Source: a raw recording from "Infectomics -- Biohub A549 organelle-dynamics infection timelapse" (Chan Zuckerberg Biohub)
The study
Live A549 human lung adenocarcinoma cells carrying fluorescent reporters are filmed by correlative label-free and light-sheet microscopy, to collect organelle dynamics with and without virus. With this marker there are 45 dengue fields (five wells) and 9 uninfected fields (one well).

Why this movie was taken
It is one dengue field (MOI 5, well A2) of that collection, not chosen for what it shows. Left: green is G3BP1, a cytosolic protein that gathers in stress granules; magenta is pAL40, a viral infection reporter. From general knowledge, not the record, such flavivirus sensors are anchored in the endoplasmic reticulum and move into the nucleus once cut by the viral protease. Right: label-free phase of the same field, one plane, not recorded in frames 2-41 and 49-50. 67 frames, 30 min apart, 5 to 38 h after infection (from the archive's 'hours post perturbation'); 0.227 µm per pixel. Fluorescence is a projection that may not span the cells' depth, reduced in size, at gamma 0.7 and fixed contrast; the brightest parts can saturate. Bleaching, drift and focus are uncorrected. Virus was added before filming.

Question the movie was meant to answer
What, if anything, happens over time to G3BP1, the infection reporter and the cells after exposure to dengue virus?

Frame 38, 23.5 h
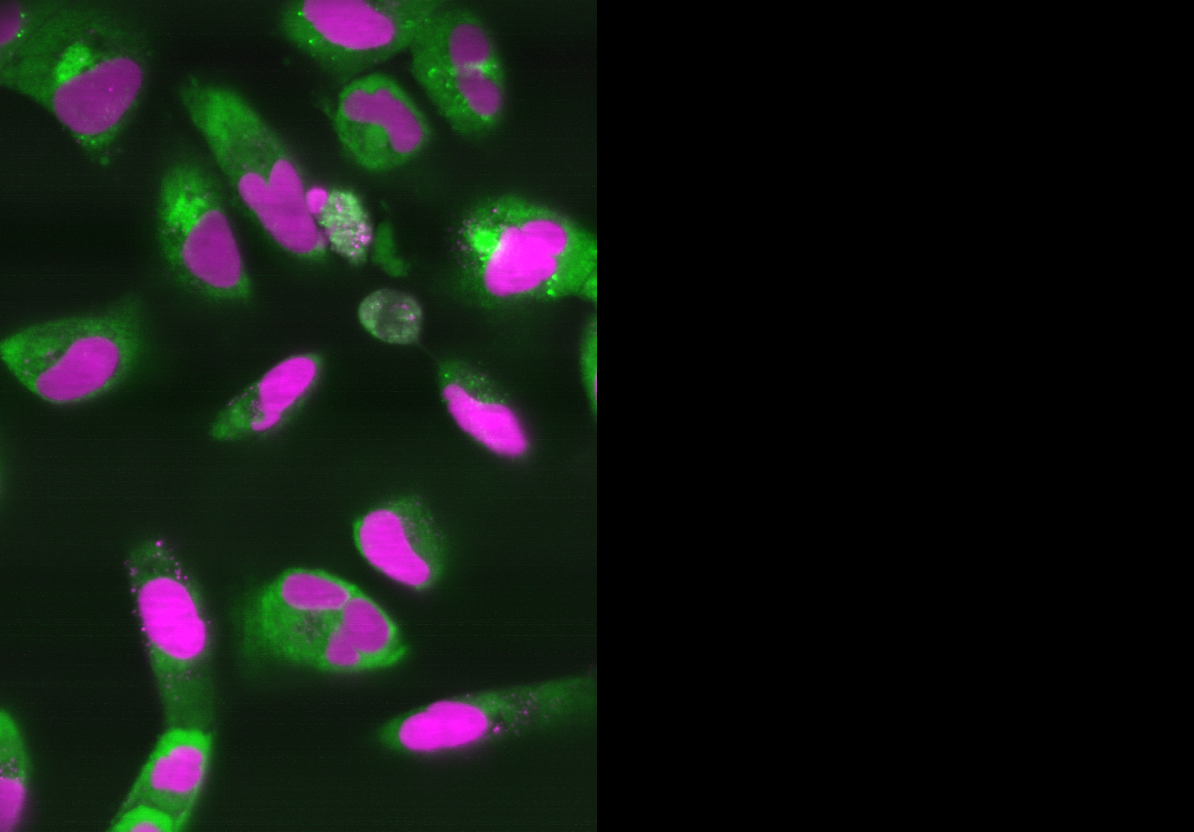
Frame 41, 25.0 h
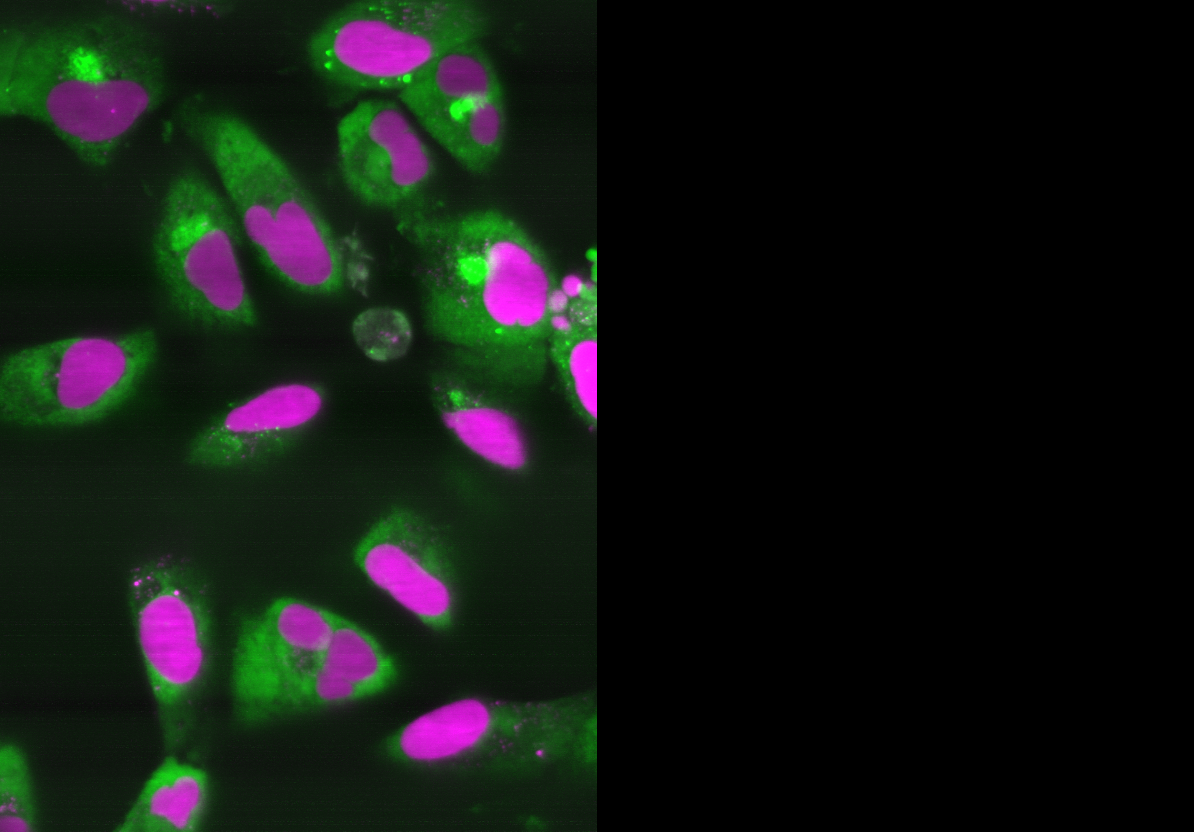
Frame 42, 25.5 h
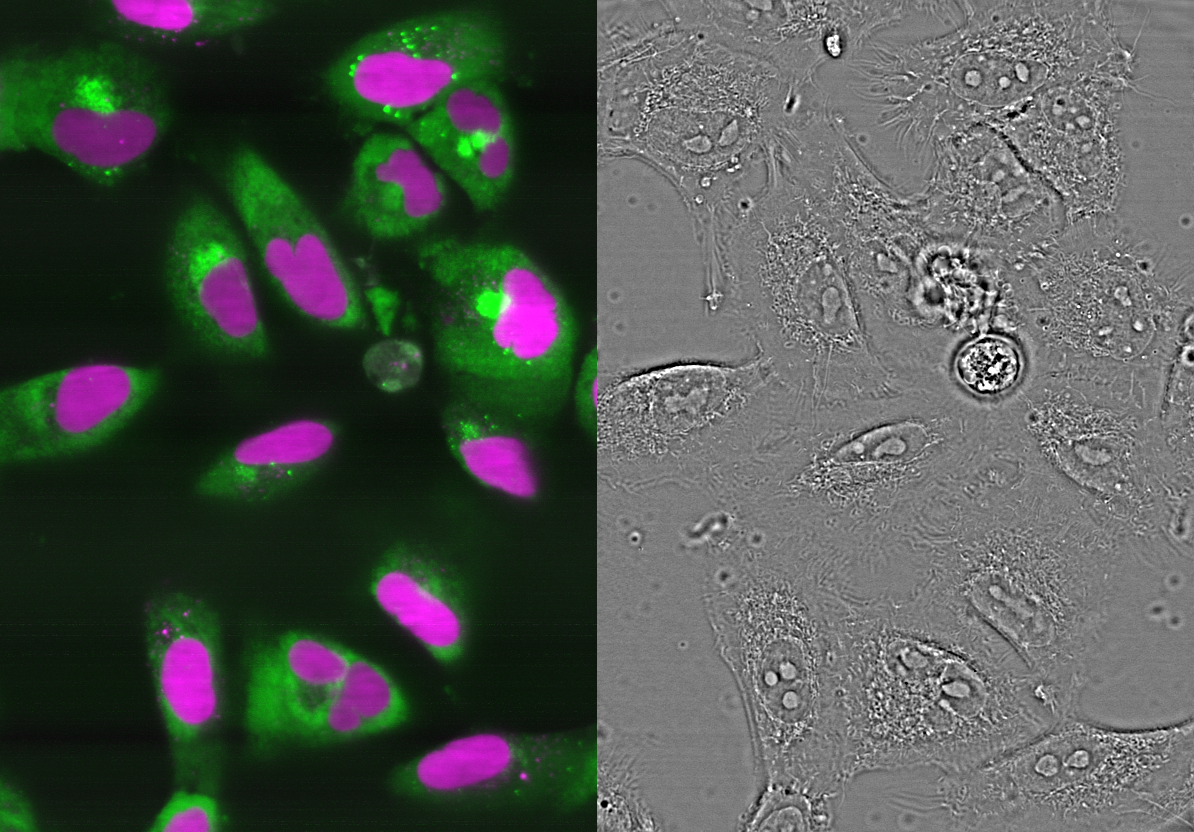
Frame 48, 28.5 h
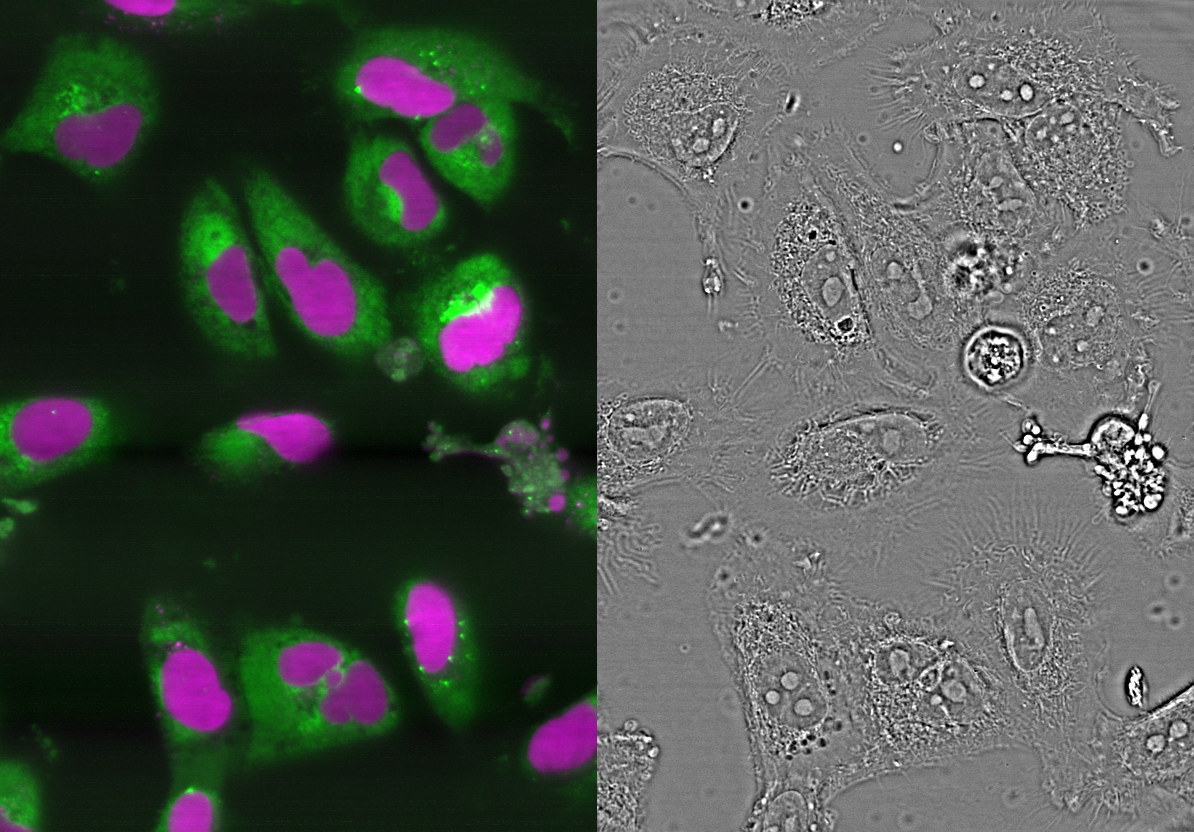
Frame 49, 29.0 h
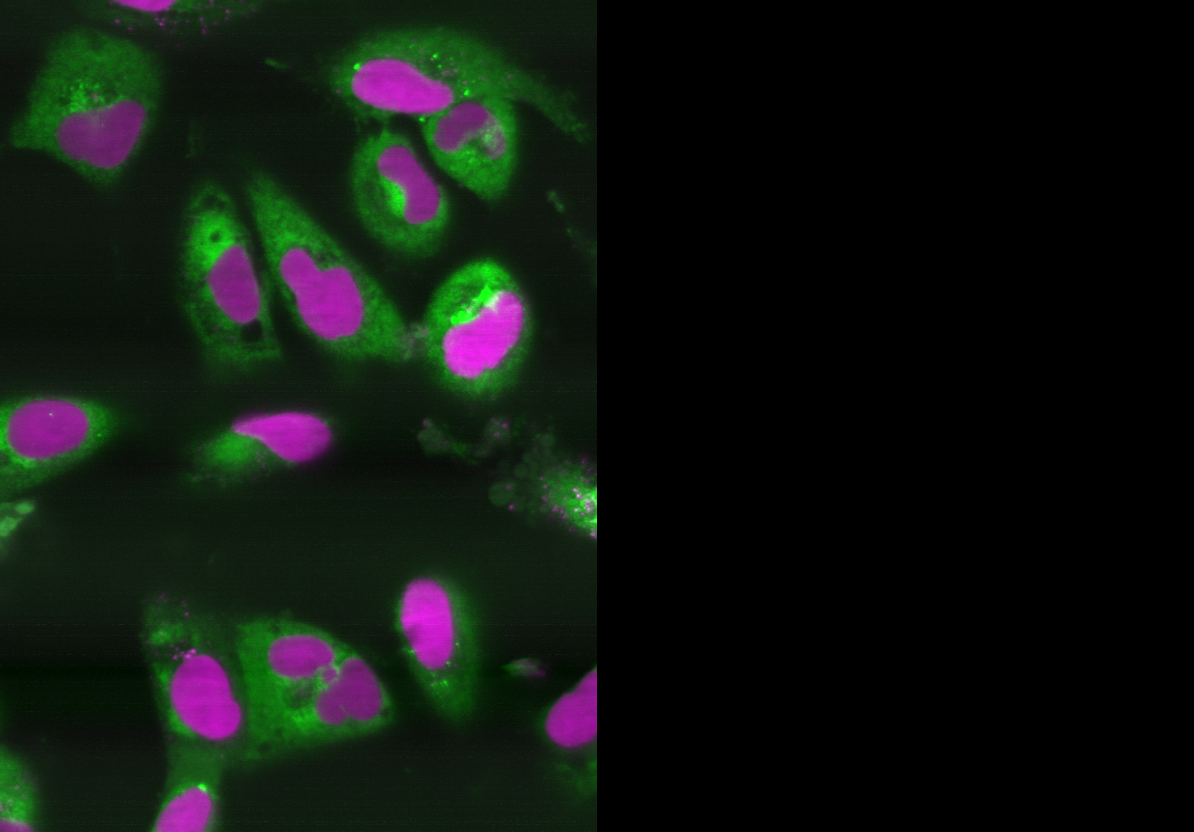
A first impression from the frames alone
A single juxtanuclear G3BP1 body is remodelled repeatedly and indents a nucleus whose edge becomes ragged. Seen: small G3BP1 spots (21 h) become a clump by the next frame (21.5 h), a compact round body in a nuclear notch (25 h), a plate flush with the nucleus (27.5 h), a mass over a deep indentation (29.5-31 h), loose granules (33-35 h), and a denser patch again at 38 h. From about 24.5 h, and clearly from 29.5 h, pAL40 overlaps G3BP1 at the contact zone. The nuclear border there then looks frayed, yet the cell stays spread. Known: flaviviruses remodel perinuclear membranes and cytoskeleton; typical stress granules are small and dispersed. Inference: G3BP1 may collect in or around a viral or centrosomal compartment that presses on the envelope and perhaps makes it locally leaky or bleb. Projection of overlapping structures is the main alternative.

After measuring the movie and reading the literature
Stress-granule protein gathers beside nuclei in dengue-infected cells
In one dengue-infected cell, dots of the stress-granule protein G3BP1 were followed within 30 minutes by a clump beside the nucleus that changed shape over hours; similar bodies were seen by eye in 4 of 4 dengue movies and 0 of 2 uninfected ones, but what they are, whether they press on the nucleus, and whether the nucleus leaks are untested or unsupported.

What could not be tested comes first. These are projections every 30 min, without markers for replication membranes, centrosome, vimentin or lamina, and without stressed uninfected cells. They cannot say what the body is, whether it pushes on the nucleus, or whether dengue causes it other than through general stress.

G3BP1 is normally spread through the cytosol and condenses into granules when translation stalls. In the cell described, small dots at 21 h are followed one frame later by a 17 µm² clump beside the nucleus. It grows to about 70 µm², is round until 26 h, elongates along the nucleus at 26.5-29 h and becomes granular by about 30-31 h; a small patch persists to the end. Display saturation makes sizes approximate. A turning disc or a depth change could contribute to the plate and the break-up, but not plausibly to the body itself.

This complete sequence was seen in 1 cell. Juxtanuclear bodies were judged by eye, unblinded, in 4 of 4 dengue movies and 0 of 2 uninfected movies from one well. The detector also gave 11 control tracks, which look like thick cytoplasm, so its counts are not a rate. An A3 cell has a plate at the nuclear pole and a B1 cell two bodies in nuclear hollows. The A3 bodies flicker off and on in frames that look like a different depth, so I do not claim fast reversibility.

The nuclear claim is weaker. At first contact the edge is less indented at the body than elsewhere in 6 of 6 frames; later it is more indented in 19 of 21 measurable frames, usually by well under 1 µm, and deeper clefts occur elsewhere. The body may fill a hollow rather than make one. The 'ragged' border is mainly green over the nucleus: in the reporter channel the outline is sharp through 31 h, then mildly rough at one lobe. Edge width at contact is not generally greater, and the reporter is lower under the overlying G3BP1 in 6 of 6 frames. Against this, reporter just outside the contact is somewhat raised in several frames, so a small leak is unlikely but not excluded. Dimming of the nucleus is shared by the field.

The archive has no paper. The nearest result opened is one-sided aggresome-like replication clusters in WNV- and ZIKV-infected A549 cells, with live Zika compartment convergence and G3BP1 in Zika replication complexes. In dengue, papers report no stress-granule increase or repressed granules. What remains new, within a limited search, is the live G3BP1 sequence in one dengue-infected cell, with similar bodies in the four dengue movies viewed.

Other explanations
1. Ordinary late stress granules coalescing beside the nucleus, no viral compartment: about 35%. For: scattered granules coexist. Against: large, single, repeatedly juxtanuclear.
2. Aggregation of the tagged reporter in dying or stressed cells: about 12%. For: many cells die; no stressed uninfected control. Against: 0 of 2 uninfected movies, including brighter cells.
3. Projection or depth change. Unlikely (<5%) to create the body. Could readily create the white overlap and 'ragged' border (about 80% for those). Could also contribute to round-to-plate (a disc turning edge-on) and to break-up. In A3 the bodies vanish at f57, return at f58 and vanish again at f62, in frames where surface protrusions become prominent: a depth or focus change is plausible, so rapid reversibility is not claimed.
4. Envelope leak or rupture at contact: about 7%. For: small local red excess in some frames. Against: no blurred edge; no diffuse cytoplasmic signal.
5. Nucleus deforms independently and the body fills the hollow: at least as likely as pressing.

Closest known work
Nearest, PMC13288479 (opened, passages): WNV and ZIKV in A549 make one-sided aggresome-like replication clusters at the MTOC in a vimentin cage; G3BP1 granules in about 30% of WNV cells at 24 h. Same: cell line, timing, one-sided site. Differs: not dengue, fixed; passages read do not put G3BP1 in the aggresome. Left as new: live dengue sequence of G3BP1 gathering into a juxtanuclear body.
PMC10754076 (opened, passages): live ZIKV replication compartments merge and converge beside the nucleus, 50-300 µm²; ER marker, no G3BP1 in passages read.
PMC6613768 (opened, passages): G3BP1 in ZIKV replication complexes; fixed.
PMC4081823 (opened, passages): G3BP1 with DENV-2 RNA in puncta, no increase in stress granules, Huh7 at 24 h.
PMC5225315 (opened, passages): DENV represses arsenite-induced granules; SG-like foci with ZIKV.
PMC10766649 (opened, passages): SUN2 and perinuclear cytoskeleton in ZIKV; no G3BP1.
JEV core/Caprin-1 work seen only as a citation; not opened.

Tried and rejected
Raw candidate counts as an infection statistic: also find thick cytoplasm. Nuclear dimming as leakage: field-wide. Solidity as notch index: insensitive (0.92-0.98), replaced by local depth. Disappearance of bodies in A3 as dissolution: withdrawn, they flicker off and on with an apparent depth change. 're-forms at 38 h': not supported. Phase as independent view of the body: nothing distinct.

